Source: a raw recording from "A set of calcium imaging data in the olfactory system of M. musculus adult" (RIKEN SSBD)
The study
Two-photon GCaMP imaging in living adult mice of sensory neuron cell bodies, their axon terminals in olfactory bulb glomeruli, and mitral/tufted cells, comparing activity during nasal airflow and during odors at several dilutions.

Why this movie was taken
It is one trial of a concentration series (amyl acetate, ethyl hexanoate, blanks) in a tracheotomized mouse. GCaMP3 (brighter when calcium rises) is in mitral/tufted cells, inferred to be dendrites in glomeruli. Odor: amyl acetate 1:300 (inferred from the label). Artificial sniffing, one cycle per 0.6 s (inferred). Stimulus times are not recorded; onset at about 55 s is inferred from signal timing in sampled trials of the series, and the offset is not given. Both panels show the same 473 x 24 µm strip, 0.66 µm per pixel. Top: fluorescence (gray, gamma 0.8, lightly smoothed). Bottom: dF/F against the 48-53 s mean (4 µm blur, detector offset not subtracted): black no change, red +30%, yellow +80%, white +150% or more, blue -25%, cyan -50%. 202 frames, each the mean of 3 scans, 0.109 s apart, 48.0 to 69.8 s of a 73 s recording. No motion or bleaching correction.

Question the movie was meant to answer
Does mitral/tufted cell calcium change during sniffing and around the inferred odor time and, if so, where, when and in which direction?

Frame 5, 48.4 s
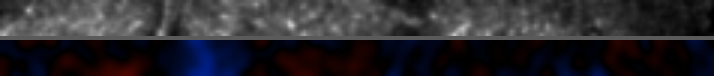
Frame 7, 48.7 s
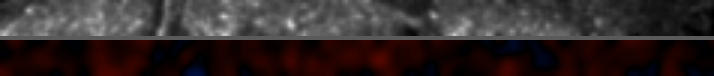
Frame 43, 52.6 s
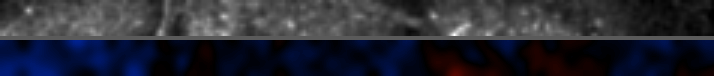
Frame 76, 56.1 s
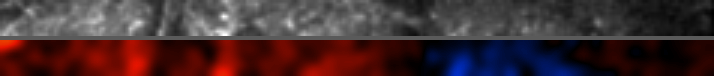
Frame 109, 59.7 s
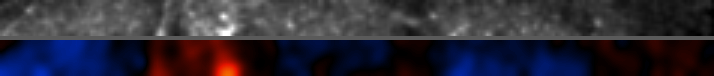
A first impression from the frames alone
One glomerulus-like group is excited about one sniff before its neighbours, whose first peak is blunted. At about 55.2-55.4 s the selective group turns clearly positive while most of the end and middle territories stay below baseline. By 56.0 s those territories are strongly raised. The kymograph shows the selective group switching on within about one or two frames. Late recruitment by a full sniff, with the expected airflow peak missing, is not explained by the 0.04-0.13 s phase offsets seen before odor. Candidates (inference) are higher receptor affinity, odor concentration building over sniffs, or an early volley that recruits inhibition and briefly holds neighbours down.

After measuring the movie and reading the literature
One sniff beat drops out before odor excitation
In all four odor trials from one mouse, and not in the one blank trial, the usual sniff-driven signal dropped out or shrank for one sniff in most of the strip, just before the main odor response, while one small patch tended to brighten; a brief pause in airflow has not been ruled out.

At rest, mitral/tufted processes across this strip brighten with every artificial sniff (0.60 s period). The question was whether one glomerulus-like group responds to odor a sniff before its neighbours, whose first beat is blunted.

The pattern is there. In the amyl acetate 1:300 movie the selective group climbs from -0.10 to +0.19 over frames 66-68, while the middle territory stays between -0.09 and -0.04, then reaches +0.36 at frame 72. The lag is 0.44-0.55 s.

The blunted beat is the strong part. In 4 of 4 odor trials the sniff bump averaged over four other territories falls to 0.28, 0.08, -0.35 and -0.26 of baseline just before the main excitation, against a null minimum of 0.73 (n=83). Fifteen of 16 region-trials fall below their own null minimum, and 0 of 35 blank cycles reach the joint level. The early excitation is weaker evidence. The selective group rises in 4 of 4 trials, but none is individually beyond the 95% null; jointly p is 0.004. Relative to the rest it exceeds every null in 3 of 4, partly because the rest falls.

A territory never excited by either odor also loses its beat in 3 of 4 trials. Affinity or rising concentration alone does not explain that. It suggests that the first odorized sniff is mainly suppressive outside a small group. The broader response follows one sniff later: the end territory in 4 of 4, the middle clearly in only 2 of 4.

What could not be tested is the cause. No flow or valve trace exists, and a one-sniff pause in airflow remains a serious rival (about 35%, against about 45%). It fits the flat traces of two territories under ethyl hexanoate. It fits poorly with the normal or larger rises in the selective group and a thin group at x 392-415 in 4 of 4 trials, with normal raw heights elsewhere under amyl acetate, and with the blank. Lateral inhibition and reduced sensory input are not separated; dual imaging elsewhere found calcium suppression usually accompanied by less glutamate.

Weak beats also recur later during and after odor, though the first is deepest in every trial. Three-scan averaging blurs order within a cycle but cannot delete a beat only in odor trials; both halves of the strip agree; motion and saturation are negligible.

The nearest paper opened shows early glomeruli excited and later ones suppressed within one sniff. A skipped airflow beat was not found in ten searches, but the probable source paper could not be read. All data are one mouse, one field, one trial per condition. A flow sensor and photoionization detector would settle it.

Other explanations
1. Brief loss of airflow when the odor line switches. About 35%. For: several regions, including never-excited B, lose the beat together; in Ehx100 and Ehx300 L and B show almost no rise (-0.04 to 0.01). Against: S and the x 392-415 group keep normal or larger rises in 4 of 4; L and E in Aa8100 and B in Aa300 keep normal raw heights; the blank shows none; no joint gap as deep appears near the odor's end in Aa300 or Aa8100. Not excluded: the blank may not switch the same line, and S could be released from sniff-driven inhibition when flow stops.
2. Odor arriving late or diluted in the first cycle, with affinity differences only. About 15%. Accounts for S first; does not by itself explain the lost beat in B.
3. Spontaneous S activity at onset, with a real skipped beat. Possible in any one trial; jointly p 0.004. This would remove the S part, not the skipped beat. About 4%.
4. Motion, saturation, display, averaging or baseline artefact. About 1%.

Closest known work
NEAREST: PMC12236928 (opened in passages): mitral/tufted cells of the earliest glomeruli are excited and those of later ones suppressed, for more than 180 ms. Same: early selective excitation with suppression elsewhere. Left as new: loss of a whole airflow-driven beat across most of a strip, including a never-excited region, one sniff before broad excitation; its lags are tens of ms within one sniff.
PMC8059884 (opened in passages): glutamate drive facilitates, adapts or is suppressed over successive inhalations, and calcium suppression nearly always accompanies less glutamate. Differs: no skipped airflow beat in passages read; favours reduced input over lateral inhibition.
PMC6397951 (opened in passages): glomerulus-specific latencies over about 150 ms. Differs: within a sniff.
PMC11908152 (opened in passages): suppression in some glomeruli grows with excitation in others. Differs: onset order not treated in passages read.
PMC3610170 (opened in passages): response changes with sniff number. Differs: no pre-excitation drop in passages read.
PMC7378796 (opened in passages): airflow locking; background only.

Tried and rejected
S alone: 0 of 4 trials individually beyond the 95% null by cycle mean; raw rise exceeds all nulls in 1 of 4, Aa8100. Therefore no claim rests on S in one trial.
Airflow gap tested by raw height with late peaks allowed: fails to predict S, x 392-415, L and E in Aa8100 and B in Aa300, but fits L and B in both ethyl hexanoate trials.
Uniqueness: joint bump below 0.73 also in later odor or post-odor cycles: 2 in Aa300, 6 in Aa8100, 15 in Ehx100, 16 in Ehx300; 0 in blank. The first one is the deepest in every trial, and none precedes it.
Averaging and excerpt: each frame is the mean of 3 scans (0.109 s), which blurs order within a cycle but cannot create or remove a 0.6 s beat only in odor trials. S steps agree in the upper and lower halves of the strip (0.12/0.12, 0.10/0.13, 0.04/0.04, 0.09/0.11), as do L's. A 24 µm strip shows only part of each group.
Dropped: affinity or rising concentration as sole cause, because never-excited B loses its beat in 3 of 4.

